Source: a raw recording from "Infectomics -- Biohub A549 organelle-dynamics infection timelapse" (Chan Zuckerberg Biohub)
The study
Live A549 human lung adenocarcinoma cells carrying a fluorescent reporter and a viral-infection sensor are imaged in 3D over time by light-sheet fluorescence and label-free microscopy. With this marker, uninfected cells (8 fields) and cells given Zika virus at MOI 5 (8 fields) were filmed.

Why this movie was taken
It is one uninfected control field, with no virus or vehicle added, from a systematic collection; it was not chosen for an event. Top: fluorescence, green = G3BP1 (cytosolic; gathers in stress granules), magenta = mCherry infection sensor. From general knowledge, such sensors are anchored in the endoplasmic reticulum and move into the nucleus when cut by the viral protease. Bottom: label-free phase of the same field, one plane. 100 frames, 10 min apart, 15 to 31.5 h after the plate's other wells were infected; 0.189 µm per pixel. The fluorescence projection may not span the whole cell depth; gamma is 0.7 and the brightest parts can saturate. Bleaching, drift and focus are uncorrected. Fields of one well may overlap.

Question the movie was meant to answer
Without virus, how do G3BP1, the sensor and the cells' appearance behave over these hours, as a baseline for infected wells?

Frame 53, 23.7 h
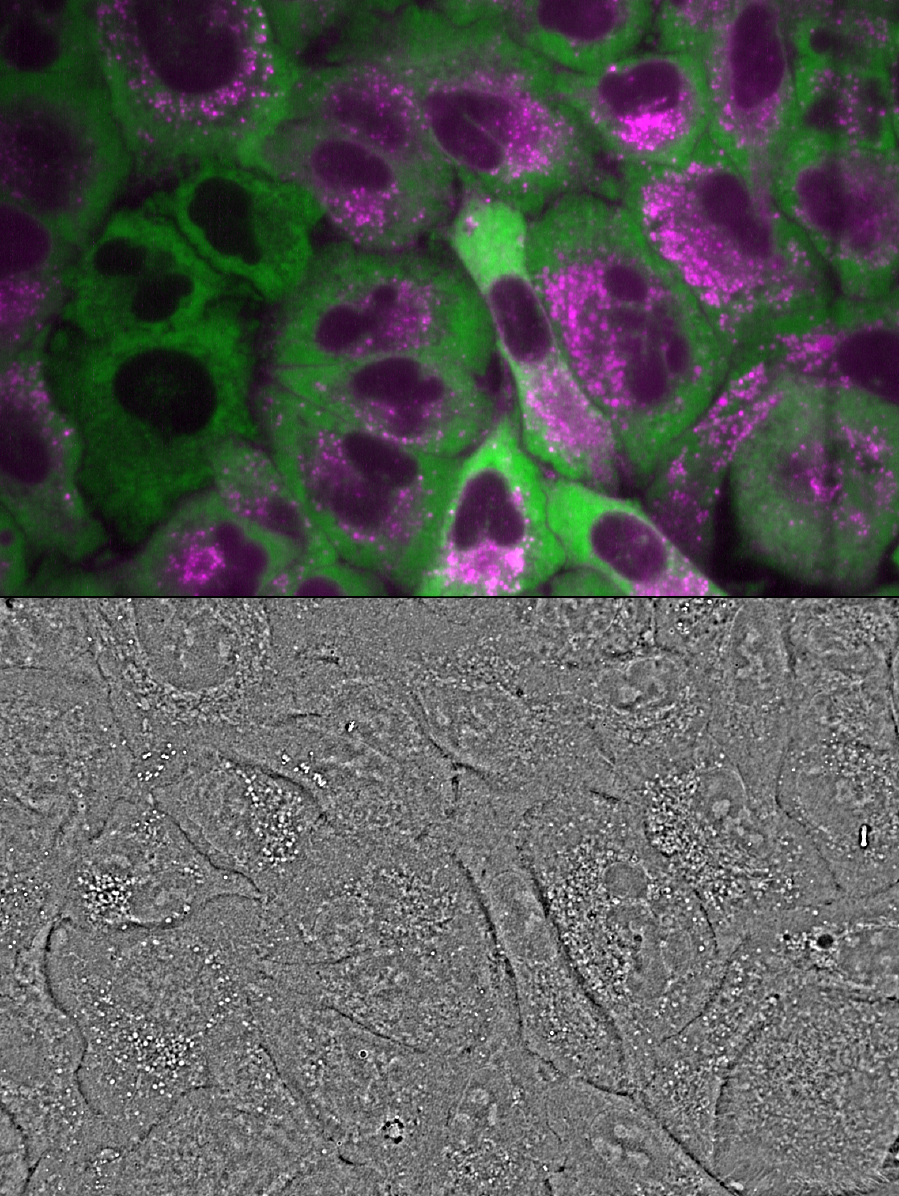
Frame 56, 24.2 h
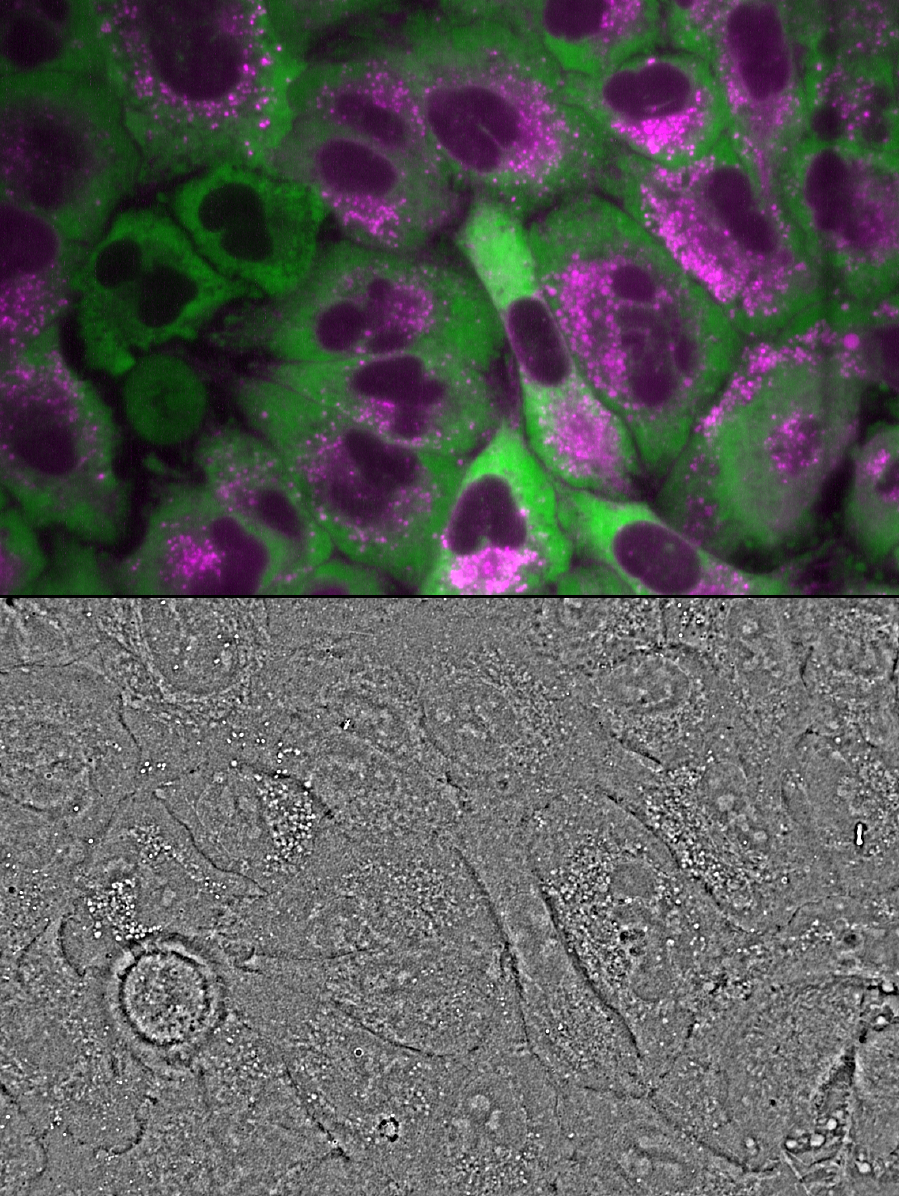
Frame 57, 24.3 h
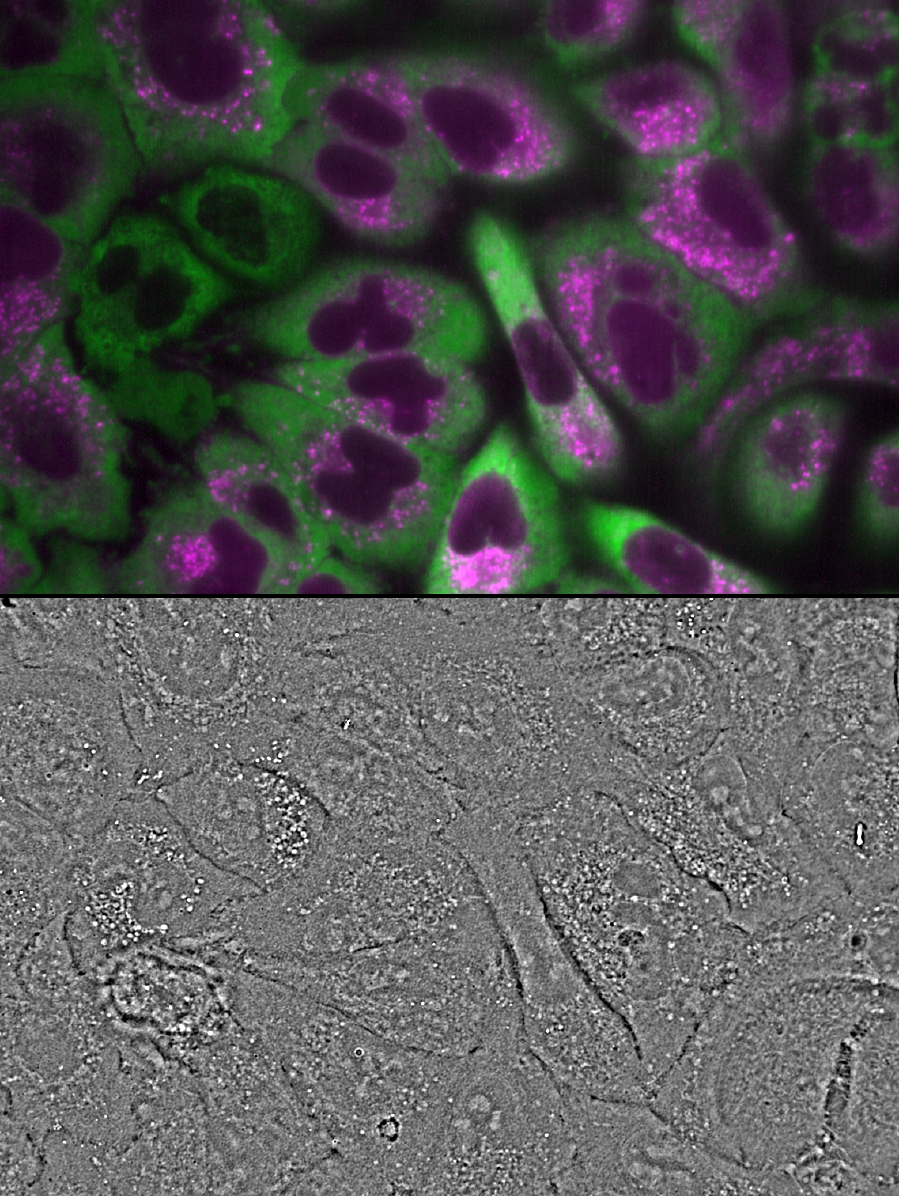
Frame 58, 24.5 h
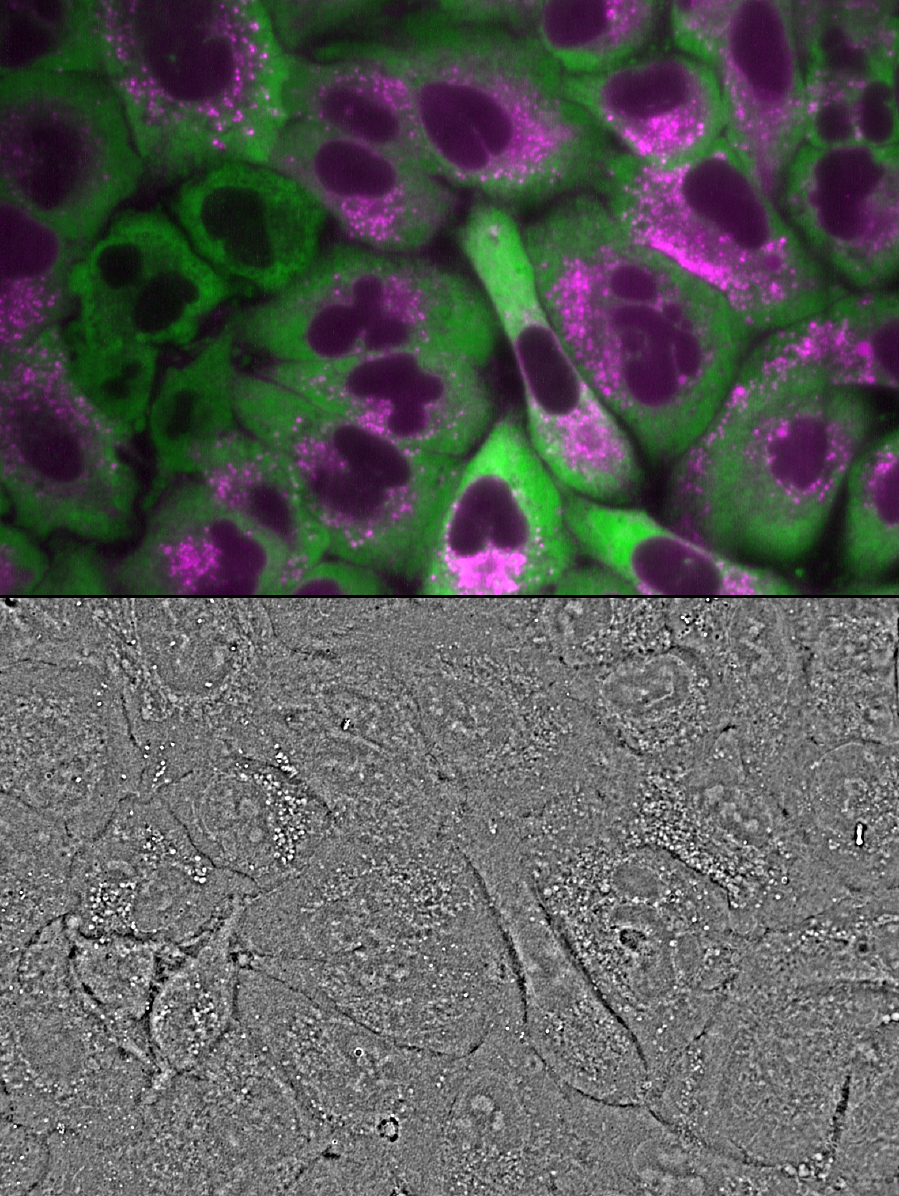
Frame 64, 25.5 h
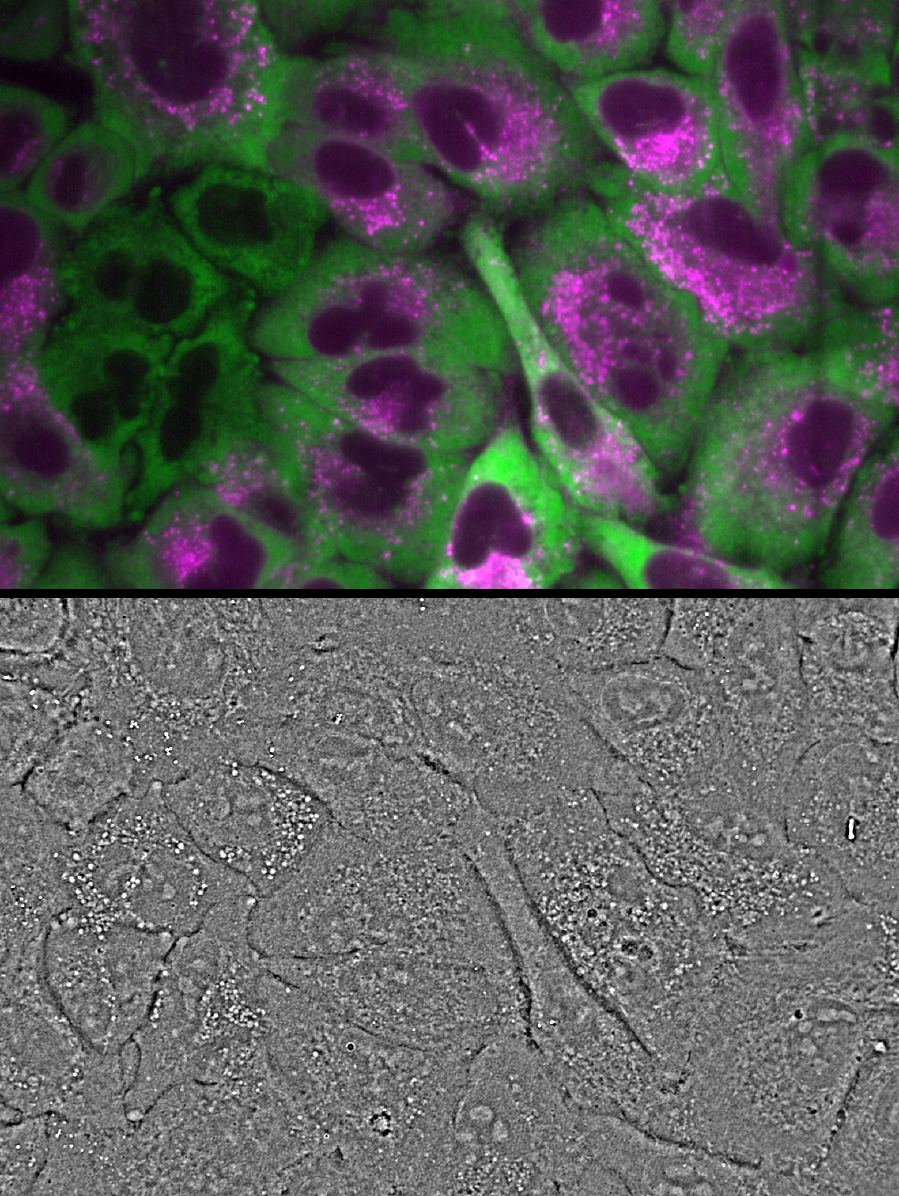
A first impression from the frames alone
Compact sensor-rich, G3BP1-poor body condenses under a cell border, with no resolved nucleus. A hazy sensor patch lies below the arc of puncta along the large right-hand cell from about 22.5 to 24.2 h. After that cell divides and respreads, the arc fades. The lower patch persists and becomes a discrete rounded body from about 27 to 31.5 h, with strong sensor, little G3BP1 and no clear nuclear exclusion. The notes never follow it. I infer that it is the remaining end of the lower daughter of the apparent tripolar division, either a process squeezed under its neighbour or an anucleate fragment. An unrelated cell entering from the border is also possible.

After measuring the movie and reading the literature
Tip of a cell's arm stays behind
In one event in an uninfected culture, a lung cancer cell's arm, about 50 micrometres long, lost its visible middle as a neighbour divided and spread back over it, and its tip stayed as a compact body with no nucleus that could be seen for nearly seven hours; whether it was truly cut off is untested.

What cannot be tested comes first. There is no z-stack, DNA label or membrane label here, so true separation and true absence of a nucleus are inferred, from one event.

The compact, sensor-rich, G3BP1-poor body is real: it appears in fluorescence and as a granule-filled area with a phase outline. In frames 80-100 it covers 111-159 µm2 with a sensor/G3BP1 ratio of 2.7-5.0, while boxes in two neighbours give 1.05 and 1.23. It gets rounder, but its area does not shrink, so 'condenses' is too strong.

At frames 17-23 a large cell divides into three visible lobes. Puncta of the lower daughter pass down a cleft beside a large neighbour, and a faint patch appears at the bottom by frames 32-36; nothing is seen entering from the border. When the neighbour rounds to divide, at frames 54-55, one continuous strip joins the patch to a nucleated cell. That cell is most likely the lower daughter, though its nucleus is partly covered in between.

The neighbour then divides and spreads back. Mid-arm puncta fraction falls from 0.25 to 0.01 by frame 61 and sensor from about 0.25 to 0.10, while the tip keeps 0.16-0.20 at frames 59-63. The tip stays for nearly seven more hours.

Could the display make this? A projection adds the neighbour's G3BP1 once it lies over the arm, which lowers the ratio by itself; it should not remove sensor puncta. But puncta counted on the path at frames 44-52 may belong partly to the large cell, and the path was not drift-corrected. A projection that misses depth could hide a tether. Nothing was averaged over time.

Measurements against the reading: the first nucleus test did not discriminate. The second gives 0.69-0.90 for the body in 9 of 9 frames, but the weakest of four real nuclei is 0.67, and the synthetic control (0.43-0.50) was darker than several real nuclei. Phase shows a line from the body's corner under the large cell at frames 91-100. The arm's ratio, 1.23 in a box, does not match the body's 3.6-4.5. Mid-arm sensor rises again from frame 68.

I keep arm-tip origin at about 80% and complete separation at about 50%. That the division cut the arm is timing only. Rear or arm loss leaving a living fragment is known, nearest in Bartonella-infected endothelium and in perturbed dendritic cells; only the setting may be new. No similar body was noticed in 2 of 2 other same-well fields.

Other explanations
1) Still-connected process with a thin hidden tether, about 30%: for, phase line and tapered corner; against, no sensor strand along it in the ratio map, which cannot exclude a very thin one. 2) A small nucleated cell, or a process entering from the lower border, about 10%: for, the nucleus test leaves room; against, the patch appears at the cleft tip below descending puncta with no patch seen entering. 3) Remnant of the spindle cell's tail, about 5%: for, that tail crossed this cleft at frames 18-20; against, the cleft is nearly dark at frames 26-28 and spindle ratio is 1.05. 4) Lobe of the large cell, debris or display artefact, about 5%: against, G3BP1 boundary, phase outline and hours of granular persistence.

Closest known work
Nearest: PMC4063953 (opened in passages): Bartonella-mutant-infected endothelial cells fail to retract the rear, the thin link breaks, and the fragment migrates for hours. Same: stretched cell, fragment left behind. Differs: infection, subconfluent endothelium, break directly described. PMC7265309 (opened in passages): Lfc-deficient or microtubule-depleted dendritic cells rupture into motile pieces when competing arms are not retracted; perturbed leukocytes. PMC10723291 (opened in passages): a C. elegans leader cell splits into nucleated and enucleate parts on Rac-pathway loss, shown with nuclear markers. Abstracts only: PMC7614879, Ras-induced severing of a mitotic cell's own retraction fibres; PMC5674152, migrasomes, detached vesicles on retraction fibres. Left as possibly new: the setting only, an untreated A549 monolayer with a neighbour's division at the time of loss.

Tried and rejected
Border entry and spindle-tail origin: disfavoured by backward viewing. Blurred min/median nucleus test: body 0.35-0.59, real nuclei 0.16-0.45, overlapping, so it did not discriminate; its replacement separates only narrowly. Field overlap to see below the border: the other two B3 fields do not visibly show these cells. Frame 57, out of focus, excluded from the numbers.

